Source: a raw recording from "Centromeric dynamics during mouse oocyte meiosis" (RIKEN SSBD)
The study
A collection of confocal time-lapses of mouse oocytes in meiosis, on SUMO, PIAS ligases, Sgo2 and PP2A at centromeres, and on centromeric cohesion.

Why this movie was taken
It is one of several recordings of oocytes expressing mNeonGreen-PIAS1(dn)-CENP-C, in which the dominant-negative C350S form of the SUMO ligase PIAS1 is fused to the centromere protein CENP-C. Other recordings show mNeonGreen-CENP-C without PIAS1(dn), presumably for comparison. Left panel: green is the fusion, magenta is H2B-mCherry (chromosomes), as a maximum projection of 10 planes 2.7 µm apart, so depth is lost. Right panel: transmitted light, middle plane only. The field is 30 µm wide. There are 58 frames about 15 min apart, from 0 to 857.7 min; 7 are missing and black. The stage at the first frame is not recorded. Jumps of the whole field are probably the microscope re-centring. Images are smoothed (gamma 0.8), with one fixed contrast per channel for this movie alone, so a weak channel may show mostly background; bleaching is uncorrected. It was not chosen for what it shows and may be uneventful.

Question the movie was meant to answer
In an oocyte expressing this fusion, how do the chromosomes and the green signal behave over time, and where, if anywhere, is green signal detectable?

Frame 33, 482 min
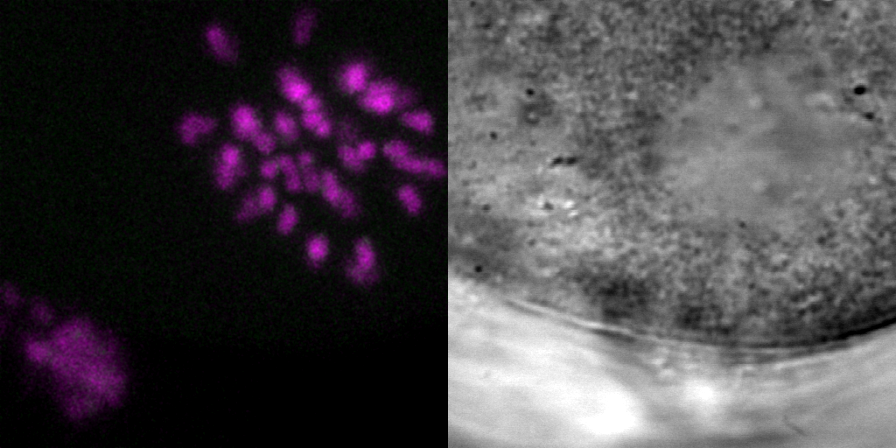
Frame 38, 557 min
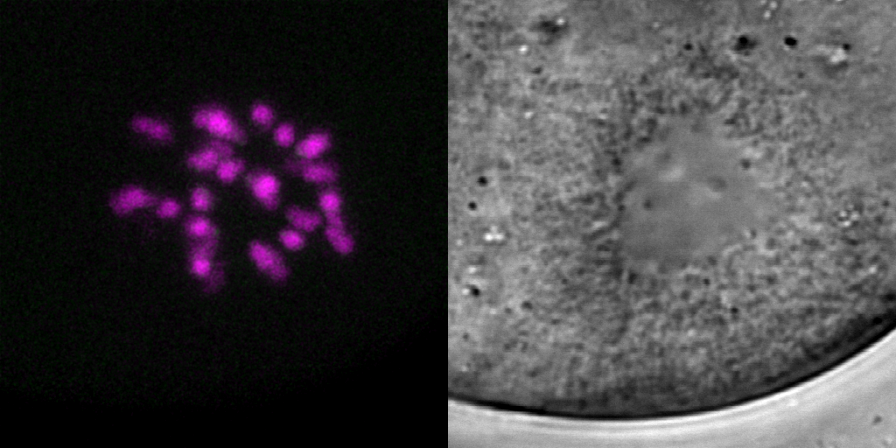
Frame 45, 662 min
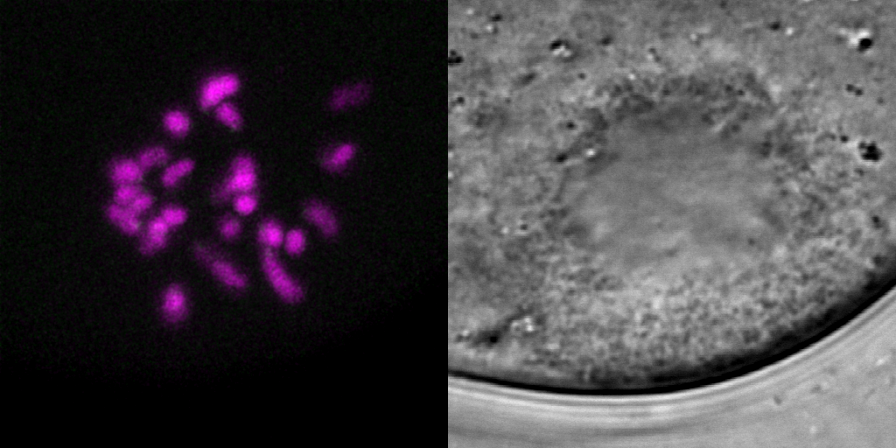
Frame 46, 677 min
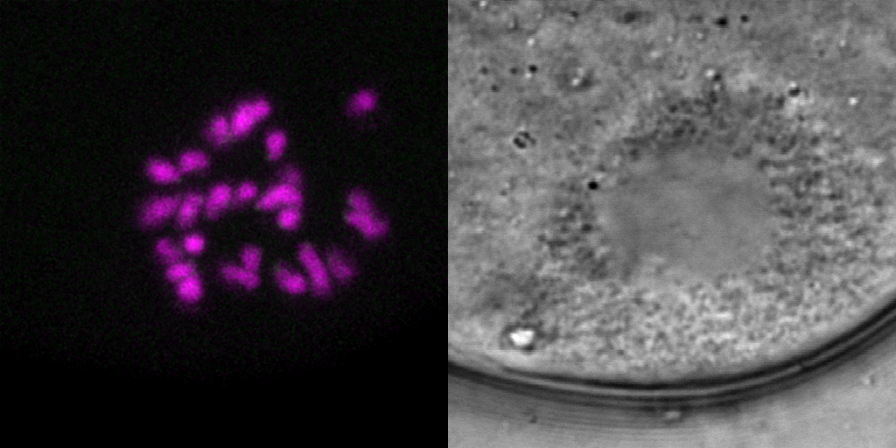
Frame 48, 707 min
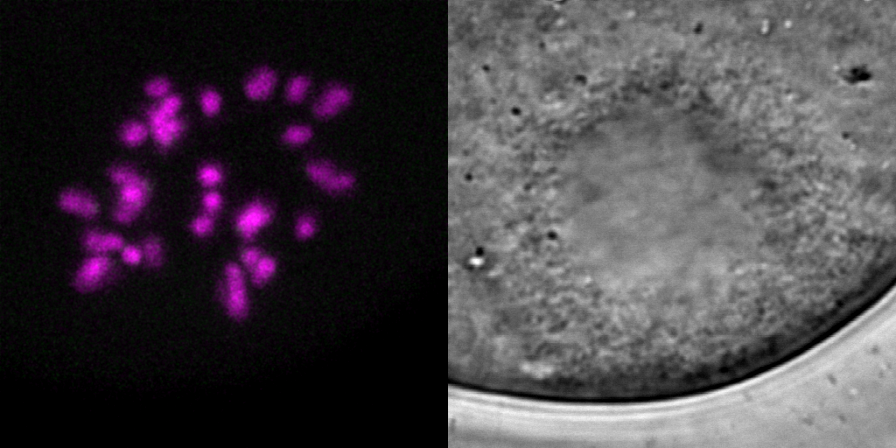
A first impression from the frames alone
More small chromosome bodies than 20 dyads, consistent with partial loss of centromeric cohesion. Seen: the retained set repeatedly resolves into more than 20 small bodies, about 25-33 in several frames, many round and isolated, while some V- or U-shaped pairs persist. Established: Sgo2-PP2A protects centromeric cohesin through anaphase I, and 20 dyads are expected. Inference: some sisters may have separated, leaving chromatids that cannot biorient. Two other oocytes that divided with this fusion also hold many small bodies, while one with CENP-C alone keeps about 20. The count is already high at 451-482 min, so any loss would date from anaphase I or soon after, not from slow fatigue during the long meiosis II delay. Counts in projection can be inflated by dyad arms.

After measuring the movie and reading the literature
Sister chromatids may separate early when centromere SUMO is blocked
After the first meiotic division, 3 of 3 dividing mouse eggs carrying a SUMO-blocking protein at their centromeres show more chromosome bodies than 2 of 2 comparison eggs with about 20, as if some sister chromatids had come apart, which is very probably the result the recordings were made to show.

Tests that would settle this could not be run: chromosome spreads with centromere and Rec8 staining, a ligase-active PIAS1-CENP-C control, and more than two CENP-C-alone oocytes. In the main movie itself the excess is modest: 9 of 23 scored frames exceed 22 bodies and 14 do not.

In a normal mouse oocyte the first division leaves 20 dyads, sister pairs held at the centromere. Here homologues separate at about 346 min, the retained set clumps, and by 406-436 min it opens into many bodies. Round ones lie beside V- and rod-shaped ones in early and late frames, and I saw no compact plate form. No single body was followed.

With one fixed segmentation, the three dividing fusion oocytes give medians of 21 (this one), 25 and 24. The two CENP-C-alone oocytes give 20 and 19 and never exceed 22. So the claim is 3 of 3 against 0 of 2, which is few. In well-spread late frames this oocyte reaches 25-27, not the 33 first reported, and nothing reaches the 40 of full separation.

The result depends on settings. Light smoothing splits the noisy control into 31 bodies, more than any fusion oocyte, and an intermediate setting brings it to 22.5 against 23 here. My first noise matching was invalid. A second, which makes a clean control over-split just as the noisy one does, leaves the excess intact with heavier smoothing: 24, 27 and 26 against 20 and 19.

Maximum projection could contribute. Overlap hides bodies, but scattered sets expose dyad arms. One fusion oocyte whose spread matches the controls still gives 24; this movie has no such compact frame. Free-standing bodies under 3 µm² number 147 of 298 in the fusion movies and 0 of 12 in controls, though the same bodies recur and control examples are few.

The best reading is partial loss of sister cohesion. What is seen is more and smaller bodies. That they are single chromatids is inferred. That blocked SUMO is the cause, and that loss falls in telophase I, are untested here: green is diffuse in this oocyte, and control dyads often look single-focused too.

It is not new. The probable source, Ding et al. 2018, was not readable. Its title concerns SUMO maintaining centromeric cohesion through the meiosis I-II transition, and the nearest paper opened, PMC12436617, cites it for SUMO and PIAS being required after anaphase I. Nothing beyond that is established here.

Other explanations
Probabilities are for L23 alone.
1. Dyad arms or projection counted as extra bodies, about 17%. For: L23 is more scattered than either control, so arms may be better resolved; its count rises with spread (r 0.4). Against: L12 at control-like spread still gives 24 against 19-20; overlap lowers counts.
2. Noise over-splitting, about 3%. For: it does inflate L19 and, when added, L7. Against: L23 is cleaner than L19, and the excess remains at sigma 3-4 after noise matching.
3. Homologue non-disjunction leaving extra dyads, about 7%. Against: does not predict more small bodies in three oocytes. DNA content cannot be measured in a maximum projection.
4. Sister separation during anaphase I rather than telophase I or later: a timing variant of the best explanation, not distinguished.
5. Slow cohesion fatigue during long meiosis II: early frames 33-36 gave 26-28 with polar-body pieces included; I did not score them separately without those pieces, so this is disfavoured, not excluded.
6. Low light or an oocyte-to-oocyte effect unrelated to SUMO: only 2 controls, partly from different sessions (L7 and L12 from 171226; L19, L23, L25 from 180105), although each session has one control and shows the difference.

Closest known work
Nearest paper opened: PMC12436617 (passages). Same: single sister chromatids after meiosis I in mouse oocytes, and it cites Ding 2018 for SUMO/PIAS in cohesin maintenance. Differs: its own perturbation is separase lacking cyclin B1-dependent inhibition.
PMC8629431 (passages): bivalents whose centromeric REC8 was cleaved become single chromatids after meiosis I, live with H2B-mCherry. Same read-out, different cause.
PMC9194678 (passages): cites Ding 2018 among papers on SUMOylation at the MI-MII transition.
PMC7072534 and PMC8013787 (searched inside): no passage on SUMO found in what was returned.
Ding et al. 2018: no PMC copy found, not opened; conclusion known second-hand, apparently the same as here.
Abstract only: PMC5612927 (Mps1 inhibition and Sgo2); PMC5454377 (premature sister separation with age).
Left as new: nothing established.

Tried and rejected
Light-smoothing counts: over-split the noisy control L19. First noise matching: did not reproduce L19's over-splitting; replaced by a check. Meiosis I bivalents as calibration: unreliable, 25-74 in L19 and 12-34 elsewhere. Green foci as a centromere count: controls give medians of 51-58, above the 40 possible, and L23 foci (39-101) are speckle. Projected H2B total: drifts upward in meiosis II, unusable as DNA content. Isolated-body sizes with an area cap: truncated, replaced by the uncapped test in a check. Not done: following single pairs (15-min steps too coarse), controls L3 and L5, blinded hand counts.

